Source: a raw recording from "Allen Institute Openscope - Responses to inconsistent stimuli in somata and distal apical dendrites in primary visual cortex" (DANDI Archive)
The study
Mice were habituated to head-fixation on a running disc and to consistent visual sequences (Gabor images, squares flowing one way). Inconsistent events were then introduced over three or more sessions during two-photon imaging of pyramidal neurons in primary visual cortex, in one of four planes: cell bodies or distal apical dendrites, layer 2/3 or layer 5. It asks how each compartment responds to pattern violations and whether this changes with experience.

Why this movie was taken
It is one excerpt of many recordings, not chosen for what it shows. Awake male mouse 413663 (Cux2-CreERT2;Camk2a-tTA;Ai93, 93 days), session 3 of 3 deposited; layer 2/3 distal apical dendrites, 50 µm deep (a few cell bodies may lie in the plane). GCaMP6f brightens when calcium rises. Left: fluorescence, fixed contrast. Right: dF/F against each pixel's median in this clip, black 0% to white +57%, so decreases and steady signals do not show. 160 frames, 0 to 47.58 s, about 0.3 s apart, each averaging 9 raw frames; smoothed; 1.04 µm pixels. Authors' motion correction only. Squares flow rightward (nasal to temporal) at 50 degrees/s throughout; 25% reverse from 13.4 to 17.4 s. Recorded 2 s mean running speeds are 1 to 16 cm/s, generally slower later; pupil about 0.70 to 0.59 mm.

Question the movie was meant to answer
Does dendritic calcium activity change, where and when, during inconsistent flow compared with consistent flow before and after?

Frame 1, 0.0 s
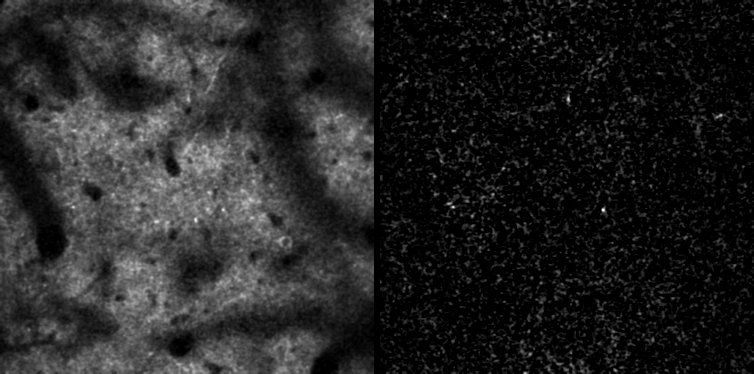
The apical tufts of layer 2/3 pyramidal neurons fill this plane in layer 1, where their finest branches interweave too densely for most to be told apart. GCaMP6f in these neurons makes the neuropil glow, while blood vessels, which lack the indicator, leave dark bands and round gaps. One thin dendrite runs obliquely through the upper field, and a small ring at lower right is probably a cell body with the indicator excluded from its nucleus.

From other work, tufts receive much long-range feedback input, whereas feedforward visual drive arrives largely nearer the soma. Tuft calcium can rise through NMDA receptors at active synapses, through voltage-gated channels during local spikes, or when somatic action potentials propagate back. If feedback carries expectations, reversing a quarter of the squares could alter tuft calcium; this clip tests that, although running and arousal also vary.

For now the flow is consistent and the tufts show no broad activation. Only a few compact sites stand above their own median, two of them clear in the close-up, and the oblique dendrite is at most faintly raised. These could be calcium in spines, short dendritic segments or axonal boutons; a single frame cannot separate brief events from noise or slight tissue movement.

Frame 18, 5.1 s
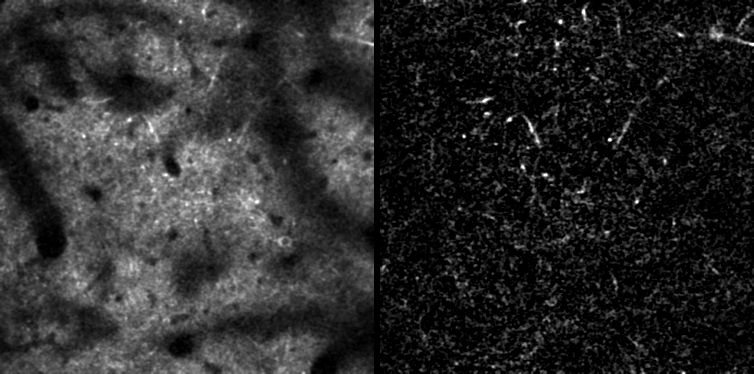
Dendritic branches of the tufts now activate in scattered, brief episodes, although the flow is still consistent. At 3.0 s a branching dendrite near the right edge flares, with a bright node and tapering arms, and fades over the next 0.9 s. From 4.2 to 4.8 s a forked dendrite holds calcium in its stem and both daughters. By 5.1 s the daughters have faded, while a curved segment at the stem and other stretches tens of micrometres long stand out. One, in the upper right corner, runs from a second bright node about 140 µm from the first, perhaps a branch point or a branch rising through the plane. It was faintly raised at 1.8 s and quiet in between, so this branch probably activated twice.

Calcium filling a fork and its daughters points to regenerative or back-propagating spikes, rather than input to single spines, which could explain the isolated puncta. Without the somata, the two spike types cannot be separated. The surrounding neuropil rises by only about 2%, so this is sparse activity, perhaps driven by vision, running or arousal. It sets a fluctuating baseline for judging the reversal.

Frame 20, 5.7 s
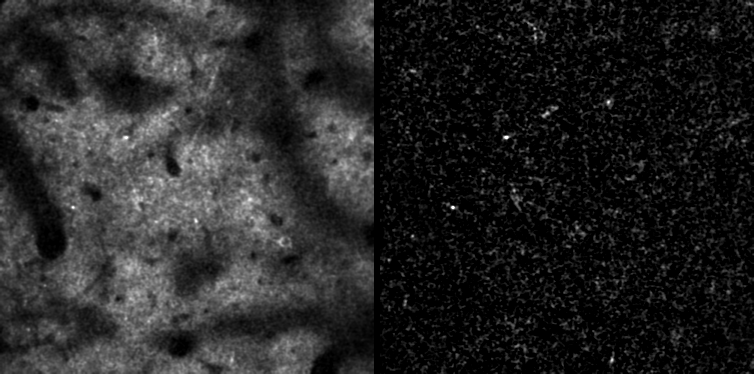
The tufts fall back to near quiet, and the dendrites that stood out at 5.1 s lose their signal together. The curved central segment halves by 5.4 s and fades further by 5.7 s. The corner node and its branch and one short segment to the left linger a little longer, the node losing about half its signal by 5.7 s. Only a few puncta and a short oblique piece now stand out, at new sites, so no activation spreads from the earlier branches.

Falling calcium after brief spikes explains this best: pumps and buffers clear it from thin dendrites quickly, and GCaMP6f fades over a few hundred milliseconds. Transients in this clip typically keep only about a third of their peak one 0.3 s step later, and they fall just as fast in another recording of the same mouse standing still. The always-bright puncta show no matching loss, so movement through focus is not needed, although a slight axial shift in a running mouse cannot be excluded. The flow remains consistent, so the drop cannot be a response to pattern violation.

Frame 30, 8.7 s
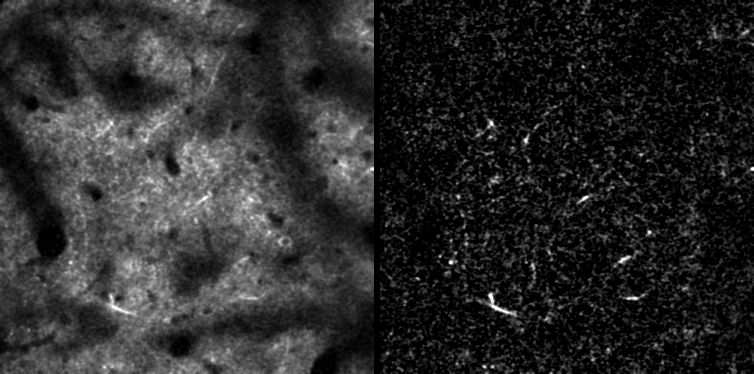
The tufts stay near quiet for about two seconds under consistent flow. Only isolated puncta come and go, such as one central spot at about 7.2 to 7.8 s, which may be a spine or bouton. Then, between 8.1 and 8.7 s, several separate dendritic pieces stand out together: a strongly bright fork beside the lower-left vessel, short segments in the center and lower right, and two fainter pieces in the upper field. The corner node is weakly raised again.

The neuropil brightens at the same step, by almost 3% and equally across the field, while the lasting puncta and small dark gaps show no matching loss of structure. This favours shared drive, such as running or arousal, making several neurons spike together so that calcium fills their branches and the finer neuropil around them. The mouse is running near its fastest in this clip, which would fit, but one episode cannot show cause. A slight axial shift may add to the picture without being needed for it. No pattern violation has occurred yet, so such synchronous episodes must be discounted when judging the reversal.

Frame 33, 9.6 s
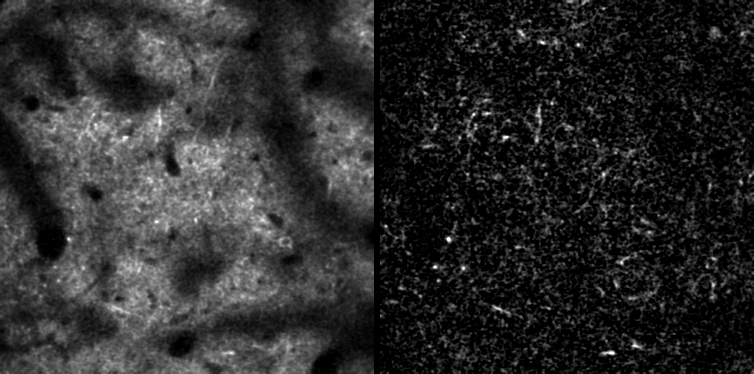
The dendrite in the upper right corner now produces its strongest transient so far, while the other branches quiet. Its bright node and the branches leaving it were weakly raised at 8.7 s. The branches peak at 9.0 s and the node by 9.3 s, leaving only a diffuse spot by 9.6 s. A fast rise and a fall by half in about 0.3 s fit calcium entering during a spike or short burst and then being cleared, as GCaMP6f would report it. It peaks as the lower-left fork dims, so the two probably belong to independently active neurons. This strengthens the earlier idea that this branch activates repeatedly.

By 9.6 s many faint fibres and puncta appear together, and the lower-left segment returns after nearly vanishing at 9.3 s. The neuropil rises with them, by about 3% in every part of the field, and the lasting puncta do not dim. A brief shared drive therefore explains the scattered reappearance better than a change of focus. Under consistent flow, single branches can fire strongly and many can rise together without any violation.

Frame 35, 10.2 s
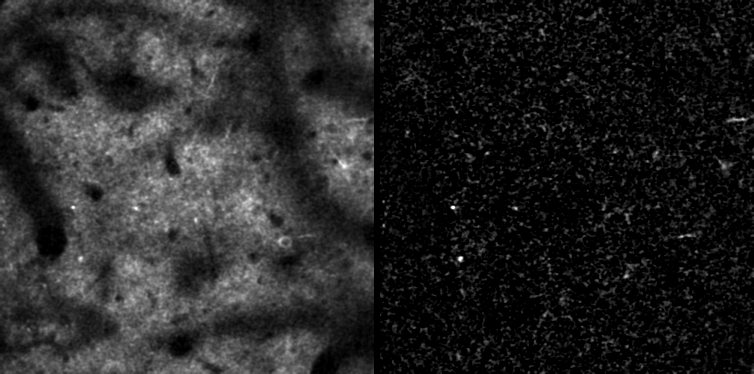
The branching dendrite near the right edge lights up again at 9.9 s, with its bright node, forked branches and a short piece below, then dims to a diffuse spot by 10.2 s. This is the dendrite that flared at 3.0 s, not the corner dendrite of 9.0 s: the two nodes lie about 140 µm apart, and the corner node is already fading as this one rises. The two probably belong to different neurons that fire independently. A nearly horizontal branch between them persists through 10.2 s.

Elsewhere, the many faint fibres of 9.6 s are gone by 9.9 s, except an upright central piece that disappears by 10.2 s. The neuropil falls with them, back to its baseline by 10.2 s, as expected when a brief shared drive ends and calcium is cleared. A thin process now stands out beside the probable cell body, but its ring does not clearly rise in dF/F, so a somatic spike is not shown. A few puncta, perhaps spines or boutons, remain. The flow is still consistent.

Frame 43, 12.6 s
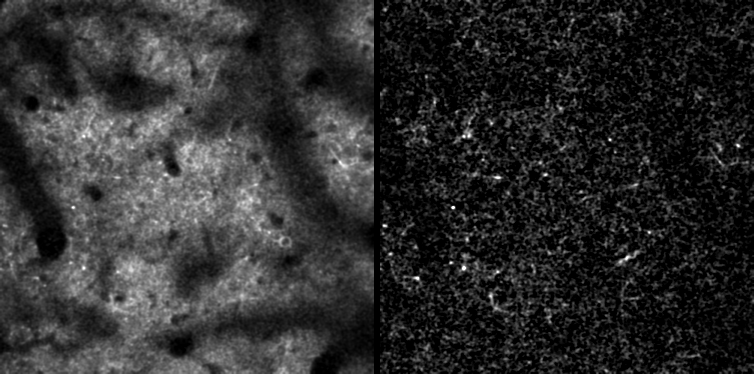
The tufts alternate between near silence and brief, scattered activity while the flow is still consistent. Almost everything is quiet at 10.5 s. By 11.1 s many separate branches stand out, including the horizontal right-edge branch and an upright forked piece in the upper center, where the upright piece lit at 9.6 s. The upright stem outlasts the rest, dimming at 11.4 s and gone by 11.7 s, as expected if calcium entered during a spike and was then cleared. At 12.0 s a short upright segment beside the small central vessel gap appears alone.

A different fork in the upper left lights at 12.3 s and dims by 12.6 s, as puncta and short pieces appear and the right-edge dendrite partly returns. The main change is in the neuropil, which climbs by about 7% between 11.7 and 12.6 s, its highest level so far and nearly equal in all parts of the field. Vessel interiors brighten far less, so this is probably calcium in many fine processes at once, perhaps driven by running or arousal. One punctum recurs at the same site, probably a repeatedly active spine or bouton. None of this can be a response to the reversal, which has not yet begun.

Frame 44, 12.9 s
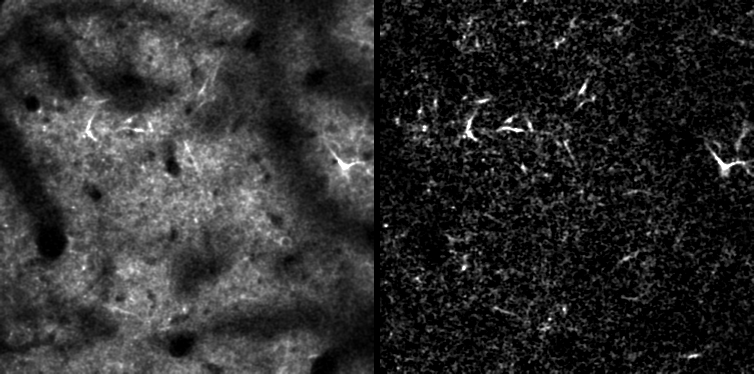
Several dendritic branches now carry their strongest signal so far, about half a second before the reversal, so this cannot be a violation response. The upper-left fork, which had dimmed at 12.6 s, returns as a bright curved segment, and a cluster of short pieces appears just beside it. The right-edge node and its branches flare strongly, and part of the oblique dendrite rises. The fork and its neighbours lie within about 60 µm and could be one tuft weaving through the plane; the right-edge dendrite, some 270 µm away, probably belongs to another neuron.

The whole neuropil remains raised by about 4%, just past its 12.6 s peak, and more branches are lit together than in any earlier frame. The always-bright puncta do not dim, so the branches seem to add calcium rather than replace another depth. Spikes in several neurons, under a drive shared across the field, explain this best. Running or arousal could supply that drive, although running here is no faster than a few seconds earlier. The fork's dip and return fit a second spike or burst refilling it.

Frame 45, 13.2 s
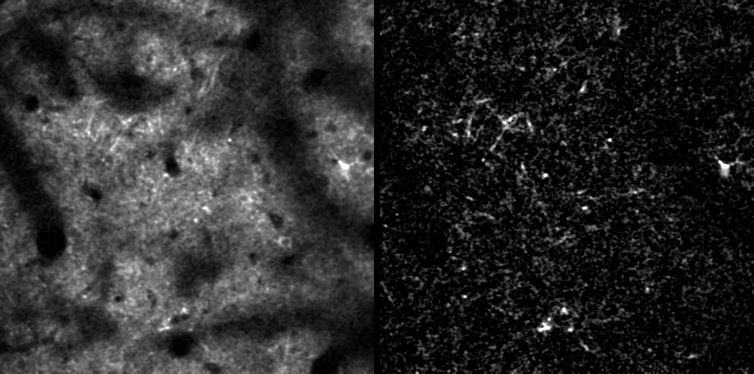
The upper-left dendrites still carry raised calcium, but the pattern of branches has changed. The bright curved fork and the horizontal segment beside it lose about a third of their signal, while thinner branches appear among them, including an oblique process that runs down from a junction and was not visible at 12.9 s. Calcium clearance could dim the first set, and later spikes could fill the second, either in other branches of the same tuft or in closely interwoven ones. The filling of whole branches makes spikes more likely than input to single spines.

The right-edge dendrite keeps a bright node, now extending downward, perhaps where its parent branch descends toward the soma, while its thinner arms lose half or more of their signal. Thin branches have more membrane for their volume, so they would be expected to clear calcium faster. A tight group of bright spots appears beside the lower vessel, probably new calcium in spines, boutons or branch ends. The neuropil is still raised but falling. The reversal is only about to begin, so none of this can be taken as a violation response.

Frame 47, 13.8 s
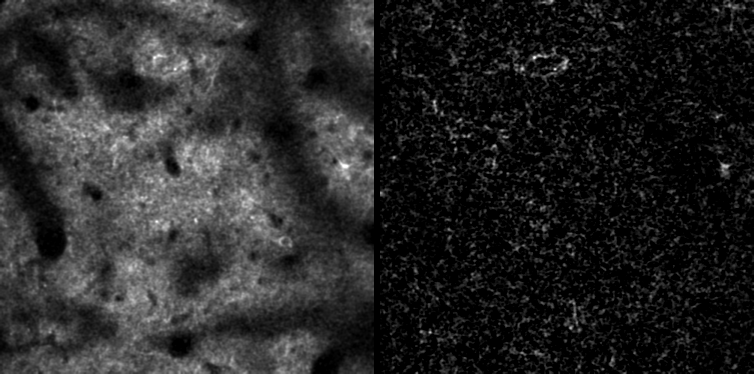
The reversal has just begun, and the tufts show no sustained rise: a burst of scattered branches at 13.5 s gives way to near quiet by 13.8 s. In that first frame around onset, the oblique upper-left process brightens, the right-edge node regains its arms, and new pieces light in the upper field, upper right corner and beside the left vessel. A fast visual response is possible. But the upper-left and right-edge branches were already active under consistent flow, the neuropil had been falling since 12.6 s and keeps falling, and a larger flare came just before, so one frame cannot link this to the violation.

Most branches lose half or more of their signal within 0.3 s, the usual pace at which transients fade in these tufts, so calcium clearance can account for it. The upper-field pieces persist as a faint oval outline, roughly 50 µm across. That is too large for a pyramidal cell body, so it is probably curving dendrites still carrying some calcium. The right-edge node stays moderately raised after its arms have faded.

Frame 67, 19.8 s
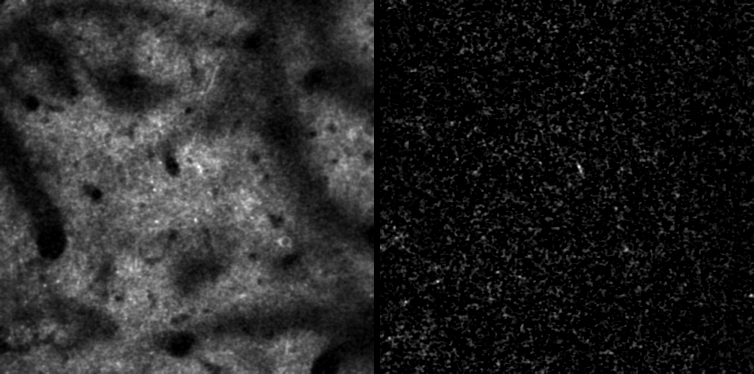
The tufts show no sustained, field-wide calcium rise while a quarter of the squares reverse. The right-edge node stays raised through 14.4 s and dips at 14.7 s, when puncta and short dendritic pieces stand out, mostly in the lower half. This resembles the mixed flares before the reversal. At 15.3 and 15.6 s a long oblique branch near the probable cell body fills, then is lost by 15.9 s.

The right-edge dendrite rises again at 15.6 s and peaks at 15.9 s, its node and tapering arms glowing while most of the plane is quiet. The node is as bright as at 12.9 s but its arms are dimmer, so this is not a stronger response than the one before the reversal. It declines over about a second to a weak trace at 16.8 s, which suits a spike burst filling the branches and then clearance. The peak comes some 2.5 s after onset in a dendrite already active under consistent flow, so a violation response is possible but unproven.

After consistent flow returns at 17.4 s, this dendrite is silent and only isolated pieces appear: one in the upper right corner at 17.7 s, a right-edge branch at 18.0 s, oblique pieces at 18.3 s and a short central segment at 19.8 s. No clear offset response follows.

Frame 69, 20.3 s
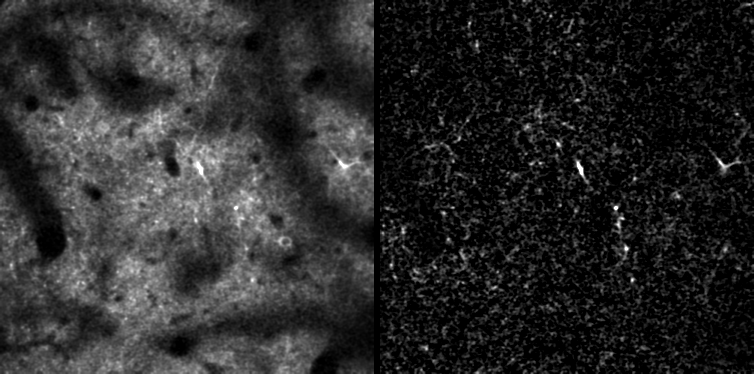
Several dendrites in the tuft plane activate within one 0.3 s step, almost 3 s after consistent flow returned. The short central segment, where a segment also lit at 12.0 s and already raised at 19.8 and 20.0 s, becomes strongly bright by 20.3 s. This stepwise rise at a fixed site suits calcium building up during repeated spikes. A spot above it and a broken row of bright spots below lie roughly along the same line, over more than 150 µm. They could be one dendrite weaving through the plane, or unrelated spines and boutons.

The right-edge node and its arms also flare, though less strongly than at 15.9 s, after some 3 s of silence. As this dendrite fires similarly before, during and after the reversal, the violation reading of its 15.9 s event weakens.

Thin upper-left branches reappear faintly. The neuropil rises with these branches, by about 2 to 3% throughout the field, so a weak shared drive, perhaps arousal or running, probably contributes.

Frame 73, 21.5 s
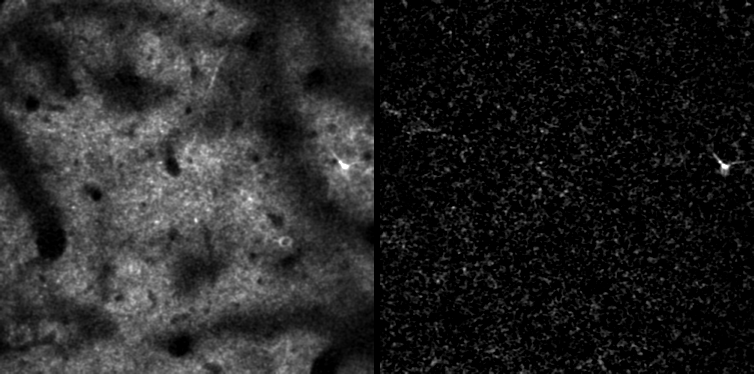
The right-edge dendrite now holds raised calcium for at least 1.2 s, while the other tuft branches gradually fall quiet. Its node and arms are strong at 20.6 s, a descending branch joins at 20.9 s, only the node stays clear at 21.2 s, and an arm returns at 21.5 s. Repeated spiking probably keeps refilling these branches faster than calcium is cleared. The node stayed raised for about as long from 12.9 to 14.4 s, across the start of the reversal. This episode comes about 3 to 4 s after consistent flow returned, so such activity does not require ongoing violation.

The bright central segment loses more than half its signal by 20.6 s and nearly all by 20.9 s, and the row below it goes too, the usual decay of a tuft transient. A different set of short pieces and puncta appears at 20.6 s, probably other dendrites firing in turn, since the neuropil is still raised across the field until 20.9 s. By 21.5 s it is back at baseline while the right-edge node is still bright, so the sustained activity then looks specific to one neuron.

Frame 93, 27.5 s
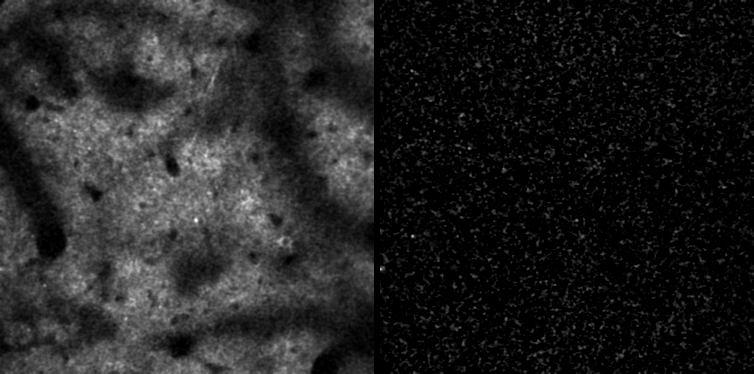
The right-edge dendrite reaches its brightest state of the clip so far at 21.8 to 22.1 s, its node and all arms filled, and then the long episode ends. At 22.4 s the node is still very bright but the arms have collapsed to stubs; the node then declines through 23.0 s and is gone by 23.6 s. Thin arms clearing before the thicker node is what surface-to-volume ratio predicts once spiking stops. A weak second rise at the same node follows at 23.9 to 24.2 s. In all, the dendrite stayed raised for almost 3 s, most of it with little neuropil change, which suggests sustained firing of one neuron.

Other branches appear briefly: elongated pieces in the upper left at 21.8 s, scattered pieces at 23.6 and 23.9 s, including one near the lower vessel, then a short beaded segment and a bright punctum at 24.5 s. Afterwards the tufts are nearly silent and only puncta remain, probably usually bright spines or boutons. The ring of the probable cell body stays in place without a rise, so no somatic firing is shown. Ten seconds after the reversal, no sustained aftereffect is visible.

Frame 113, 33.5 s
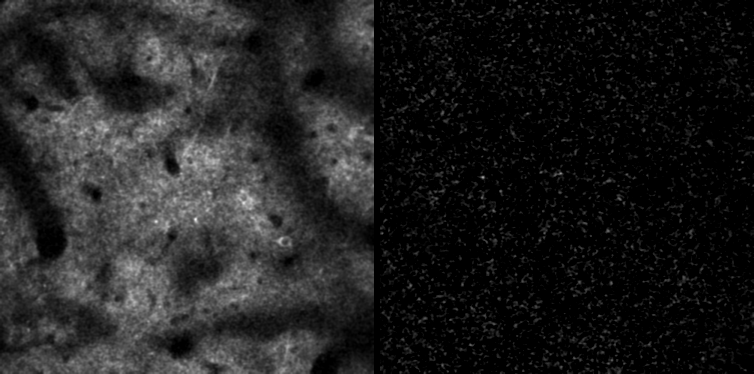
The tufts continue with sparse, brief activity under consistent flow, 10 to 16 s after the reversal. At 28.4 s only a punctum and a short horizontal branch at the right edge stand out. A descending branch below the right-edge node shows at 29.3 s, puncta and short pieces at 29.6 s, then near quiet at 30.5 s. By 31.4 s many separate pieces brighten, with a slight neuropil rise, perhaps shared arousal drive.

Below the lower vessel, a pair of short segments that also lit before the reversal is bright at 31.4 s and weaker at the same sites at 32.6 s, which suits calcium entering during spikes and then being cleared. By 32.6 s the upright segment of 11.1 s returns at its old site and a curved branch shows near the right edge.

At 32.9 s the right-edge dendrite flares with its node and arms while the rest of the field is nearly silent and the neuropil is low. It is gone within about half a second. This isolated event, 15 s after the reversal ended, needs neither shared drive nor violation. By 33.5 s the tufts are near quiet, and no delayed response to the violation is evident.

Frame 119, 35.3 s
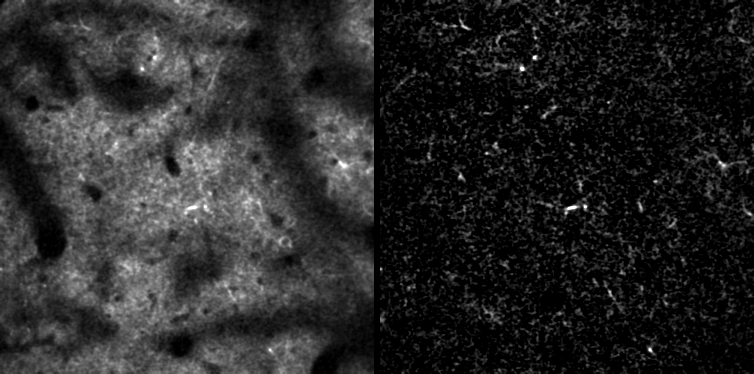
The tufts stay nearly silent for about 1.5 s under consistent flow, with only isolated puncta and faint short pieces appearing. Between 35.0 and 35.3 s many branches then stand out together. The right-edge dendrite regains its bright node and weaker arms almost 18 s after the reversal ended, again showing that its activity needs no violation. A short central segment and two compact spots in the upper field are also strongly raised in raw fluorescence, so calcium from spikes is plausible there.

The neuropil rises slightly across the field in the same half second, so a brief shared drive, perhaps from running or arousal, may underlie the synchrony. The lasting puncta do not dim as the branches appear, which gives no support to a change of focus, although a small axial shift cannot be excluded in a running mouse. The two upper spots lie along a faint curved outline like the oval of 13.8 s, perhaps the same curving dendrites active again.

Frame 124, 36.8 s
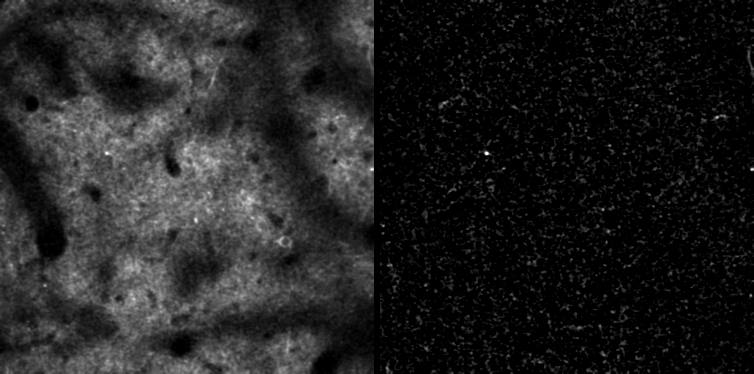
The synchronous activity of 35.3 s breaks up within about half a second, and by 36.8 s the tufts are again almost silent under consistent flow. The central segment dims in place at 35.6 s and is gone by 35.9 s, as expected if calcium entered during a spike and was then cleared. The right-edge node and arms also drop sharply within one 0.3 s step, a pace common to tuft transients here, so a single brief spike or short burst is enough to explain their flare.

An oblique branch beside the probable cell body, the same one that filled at 15.3 s, rises at 35.9 s and peaks at 36.2 s without the cell's ring rising. An upright branch in the upper field appears with it at 36.2 s. At 36.5 s both fade, and pieces light near the left vessel's end along with a short central segment, near the earlier one but at a separate site that was also active at 8.7 and 20.6 s. Different dendrites therefore seem to fire in turn, each at its own recurring site.

One punctum left of center stays in place and is strongest at 36.8 s, so local calcium in a spine or bouton is plausible there.

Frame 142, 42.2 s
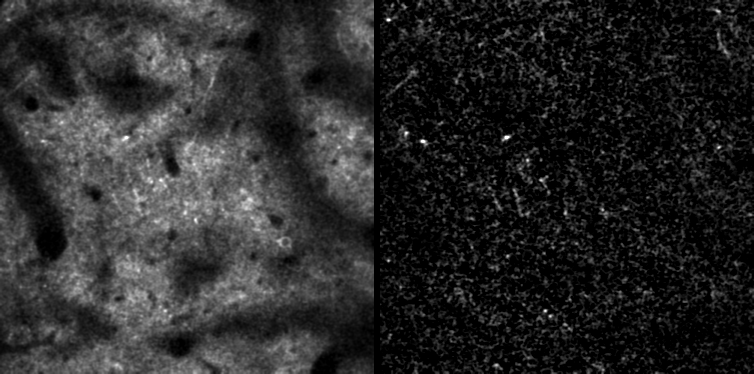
The tufts produce several brief flares under consistent flow, 20 to 23 s after the reversal ended, with near silence between them. At 37.1 s the oblique branch beside the probable cell body fills again, now with a fork at its lower end, and fades at 37.4 s. At 37.7 s thin upper-left branches brighten around a strong horizontal segment, along with a weaker upright branch toward the upper center. All are gone at 38.6 s. By 40.4 s the upright branch returns at the same site, now far brighter even in raw fluorescence, and part of the upper-left cluster returns too, but without the horizontal segment.

The oblique branch also lit at 15.3 and 36.2 s, and the upright branch at 9.6, 11.1 and 32.6 s. Such repeats suggest these branches belong to neurons that spike now and then, letting calcium fill them, and that the same dendrites stay in the plane. The missing segment probably belongs to another neuron or branch that did not fire.

The corner dendrite is weakly raised at 41.0 s. By 41.3 s both groups are quiet, apart from a curved piece and a punctum at the right edge. At 42.2 s central puncta brighten slightly with the neuropil, which rises only about 2%, so no late violation response is evident.

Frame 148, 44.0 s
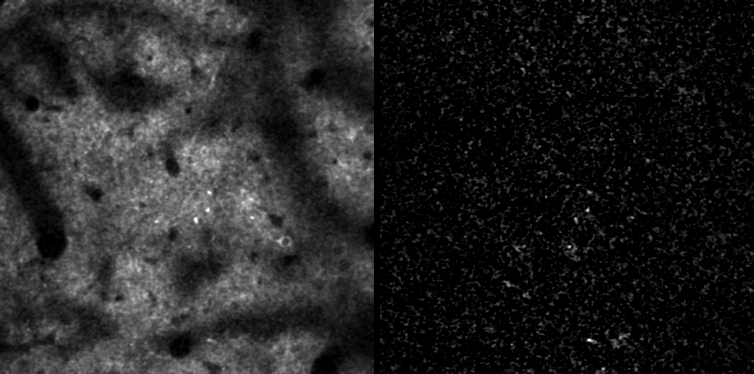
The tufts produce one brief dendritic flare about 26 s after the reversal ended, then return to near silence under consistent flow. A horizontal branch right of center is weakly raised at 42.8 s and clearer at 43.1 s. By then an upright branch just above the small central vessel gap and a curved branch to its left have also appeared. The upright branch stays at the same site at 43.4 s, bright even in raw fluorescence, with faint extensions below it as the horizontal branch weakens. It lies where the forked dendrite filled at 4.2 to 4.8 s, so probably the same dendrite is active again. Calcium filling it and its extensions points to spikes.

Nearly all of this is lost by 43.7 s. Tuft transients often fall by two thirds or more in one such step here, so calcium clearance and the fading indicator can explain it. A punctum left of center, steady from 42.2 to 42.8 s, gives way as these branches appear. At 44.0 s several central puncta stand out against a neuropil that has fallen to slightly below its median, so their sharpness need not mean new calcium.

